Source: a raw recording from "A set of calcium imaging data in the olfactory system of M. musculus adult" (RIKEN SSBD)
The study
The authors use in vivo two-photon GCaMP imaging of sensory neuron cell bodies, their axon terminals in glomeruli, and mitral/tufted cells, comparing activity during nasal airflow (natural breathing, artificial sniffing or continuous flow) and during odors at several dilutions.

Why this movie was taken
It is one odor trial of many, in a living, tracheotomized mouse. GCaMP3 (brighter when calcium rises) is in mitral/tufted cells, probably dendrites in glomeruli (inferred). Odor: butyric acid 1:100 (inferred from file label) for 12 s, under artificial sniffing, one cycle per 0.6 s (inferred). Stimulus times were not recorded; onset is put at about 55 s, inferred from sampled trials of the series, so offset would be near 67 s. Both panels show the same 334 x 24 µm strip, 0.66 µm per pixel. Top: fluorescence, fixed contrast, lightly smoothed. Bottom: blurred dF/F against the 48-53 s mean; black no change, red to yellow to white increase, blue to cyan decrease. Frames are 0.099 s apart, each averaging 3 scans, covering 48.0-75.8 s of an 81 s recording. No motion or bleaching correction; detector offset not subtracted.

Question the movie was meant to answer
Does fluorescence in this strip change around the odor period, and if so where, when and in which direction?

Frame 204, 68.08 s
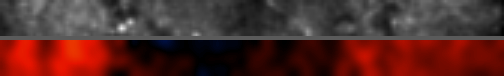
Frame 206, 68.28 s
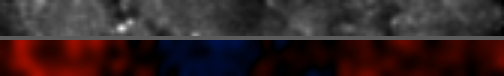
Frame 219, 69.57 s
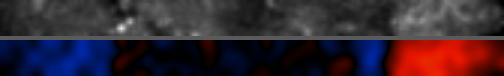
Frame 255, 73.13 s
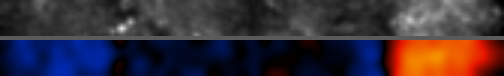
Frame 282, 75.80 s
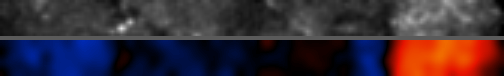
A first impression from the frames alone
One glomerulus regains strong sniff-locked activity after odor, climbing to late-odor strength. Frames: after missing a volley near 68.2 s, this territory refills by 68.97 s. Its 0.6 s peaks climb from about 30% (69.67 s) to about 50% (72.63 s) and 59% (75.60 s), with troughs near 15-20%. This nearly matches the last seconds of odor (peaks about 59%, troughs about 20%) and far exceeds the roughly 5% pre-odor rhythm. The earlier notes stress the climb but not this match. Meanwhile the two other odor-excited regions lie below baseline. My notes record the same sequence in three other trials. Inference: (a) residual butyric acid may act on a sensitive receptor while its sensory neurons recover from desensitization, which fits this being the earliest responder; (b) odor exposure may potentiate the airflow response; (c) GABAergic inhibition of sensory terminals or tufts may lift. Simple washout predicts a decline rather than a climb.

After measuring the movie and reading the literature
One smell unit restarts after odor ends
In 4 of 4 trials from one field of view, the most strongly driven region in a mouse's smell centre fell silent for about a second after a 12-second odor, then fired with each artificial sniff at up to 58-91% of its late-odor strength, later in the sniff than during the odor, while the two other odor-excited regions stayed below baseline; the cause is untested.

What could not be tested comes first: there is no odor trace, odor-free switch, dilution or sensory-terminal movie of this field, so the cause is inference. The count is one territory, one field, four trials.

The rightmost bright territory, probably one glomerulus filled with mitral/tufted dendrites, responds to butyric acid one 0.1 s frame before the others and most strongly. Its response fades about threefold in 12 s. When odor ends, the trace falls for 1.1-1.2 s without a visible volley in 4 of 4 trials. Then it alone restarts. In trial 20 its peaks climb from 0.18 to 0.59, against 0.53-0.64 late in odor. The other two odor-excited regions stay 14-26% below baseline.

The reader's match to late-odor strength holds in 2 of 4 trials (0.91 and 0.88; the others 0.71 and 0.58). In 3 of 4 the rise is a hump that declines before the movie ends.

Timing adds a new fact. On a fixed 0.6 s clock, post-odor volleys come 127-140 ms later in the sniff than late-odor ones. That figure is too generous: the weak mid-strip rhythm also moves 41-55 ms later. Relative to that strip, the delay is 63-79 ms in 4 of 4, and the post-odor phase sits between the odor and pre-odor phases. So similar peak height does not mean the odor response simply continues.

Could processing make this? Three-scan averaging and interpolation shift timing by at most 15 ms in synthetic data. The dF/F baseline is common to the whole strip, and the gray panel shows the same events. Missing detector-offset subtraction lowers percentages but creates neither selectivity nor rhythm. The strip and 75.8 s cut hide the end of the hump and other glomeruli.

I favour trace odor on a sensitive receptor recovering from desensitization, about 60%: lowest apparent threshold, strong fading, a hump, and later volleys, as reported for dilution and adaptation. Against it, the thin region faded similarly and did not return, and published habituation takes minutes to recover. Release from inhibition and an amplified airflow response remain open; phase does not decide among them.

The nearest paper I opened, PMC6768483, shows glomeruli active at odor removal through pressure change; PMC3578271 shows OFF responses. The afterimage paper could not be opened, nor the probable source, whose figures may already show this. What is left as possibly new is the gap, selective climb and phase change together. Measuring odor at the nostril across dilutions, with odor-free valve trials, would decide.

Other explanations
1. Circuit release or rebound, with inhibition of this glomerulus lifting (18%). For: far above the pre-odor rhythm while neighbours are suppressed. Against: does not by itself explain selectivity or the later fall. Not excluded.
2. Potentiated airflow response (14%). For: post-odor phase is nearer the pre-odor phase than the odor phase on the fixed clock, and equal to it in 1 of 4 (trial 17). Against: relative to the mid-strip rhythm it is still 27-72 ms earlier than pre-odor in 4 of 4, and about 3-4-fold amplification would be needed in one region only. Not excluded.
3. Airflow or pressure change as the valve returns (4%). PMC6768483 shows post-odor activation of some lateral-bulb glomeruli with vacuum or pressure change. A small sniff rephasing at the valve could also explain the 41-55 ms mid-strip shift. Against: here the rise takes 5-8 s. Needs an odor-free switch trial.
4. Odor still near stimulus level, an ordinary continuing response (3%). Against: phase change of at least 63-79 ms, gap, and loss of the other two responses, 4 of 4.
5. Motion, focus, bleaching or display artefact (1%). Against: sharp boundary, 0.6 s modulation, stable neighbours, four repeats.

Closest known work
Only passages matching search words were read in each opened paper.
Nearest opened: PMC6768483: some lateral-bulb glomeruli respond after odor removal, tied to vacuum/pressure and low concentration. Same: post-odor glomerular activation. Differs: at vacuum switching, no slow sniff-by-sniff climb, not a strongly odor-excited glomerulus falling silent first.
PMC3578271 (opened): OFF responses in 3% of juxtaglomerular cells and 2% of responding glomerular regions. Differs: transient OFF type; here the region is strongly ON too.
PMC4585128 (opened): peripheral habituation lowers M/T glomerular responses. Differs: recovery takes minutes, tested with new pulses.
PMC4672005 (opened): dilution and adaptation delay M/T responses. Differs: units, during odor.
PMC6397952 (opened): M/T cells signalling concentration decrements. Differs: single-sniff steps.
PMC8059884 (opened): increases returning slowly to baseline after offset. Differs: slow decay, no gap then climb.
PMC9352350 (opened): acid sensitivity only. PMC11908152, PMC5719977, PMC4219419, PMC12236928 (opened): nothing matching in the passages read.
PMC3761593 (odor afterimage; listed): not in the open collection, unread; possibly the closest.
Left as possibly new: gap, selective climb and phase change together, in one glomerular territory.

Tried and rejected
Spatial map as a test of odor against airflow drive: not discriminating, since post-odor maps correlate 0.87-0.93 with the early-odor map but 0.83-0.90 with resting fluorescence. Full 127-140 ms as a pure phase change: narrowed after the mid strip proved to shift by 41-55 ms too. Pump drift as the whole cause: rejected, since the right region moves 63-79 ms relative to the mid strip. The mid strip is an imperfect clock: weak (0.026-0.106), weakly odor-responsive, and possibly contaminated by out-of-focus light. Sampling and averaging (0.099 s, three scans) as the cause of the shift: rejected, synthetic error at most 15 ms. Ten searches were used.

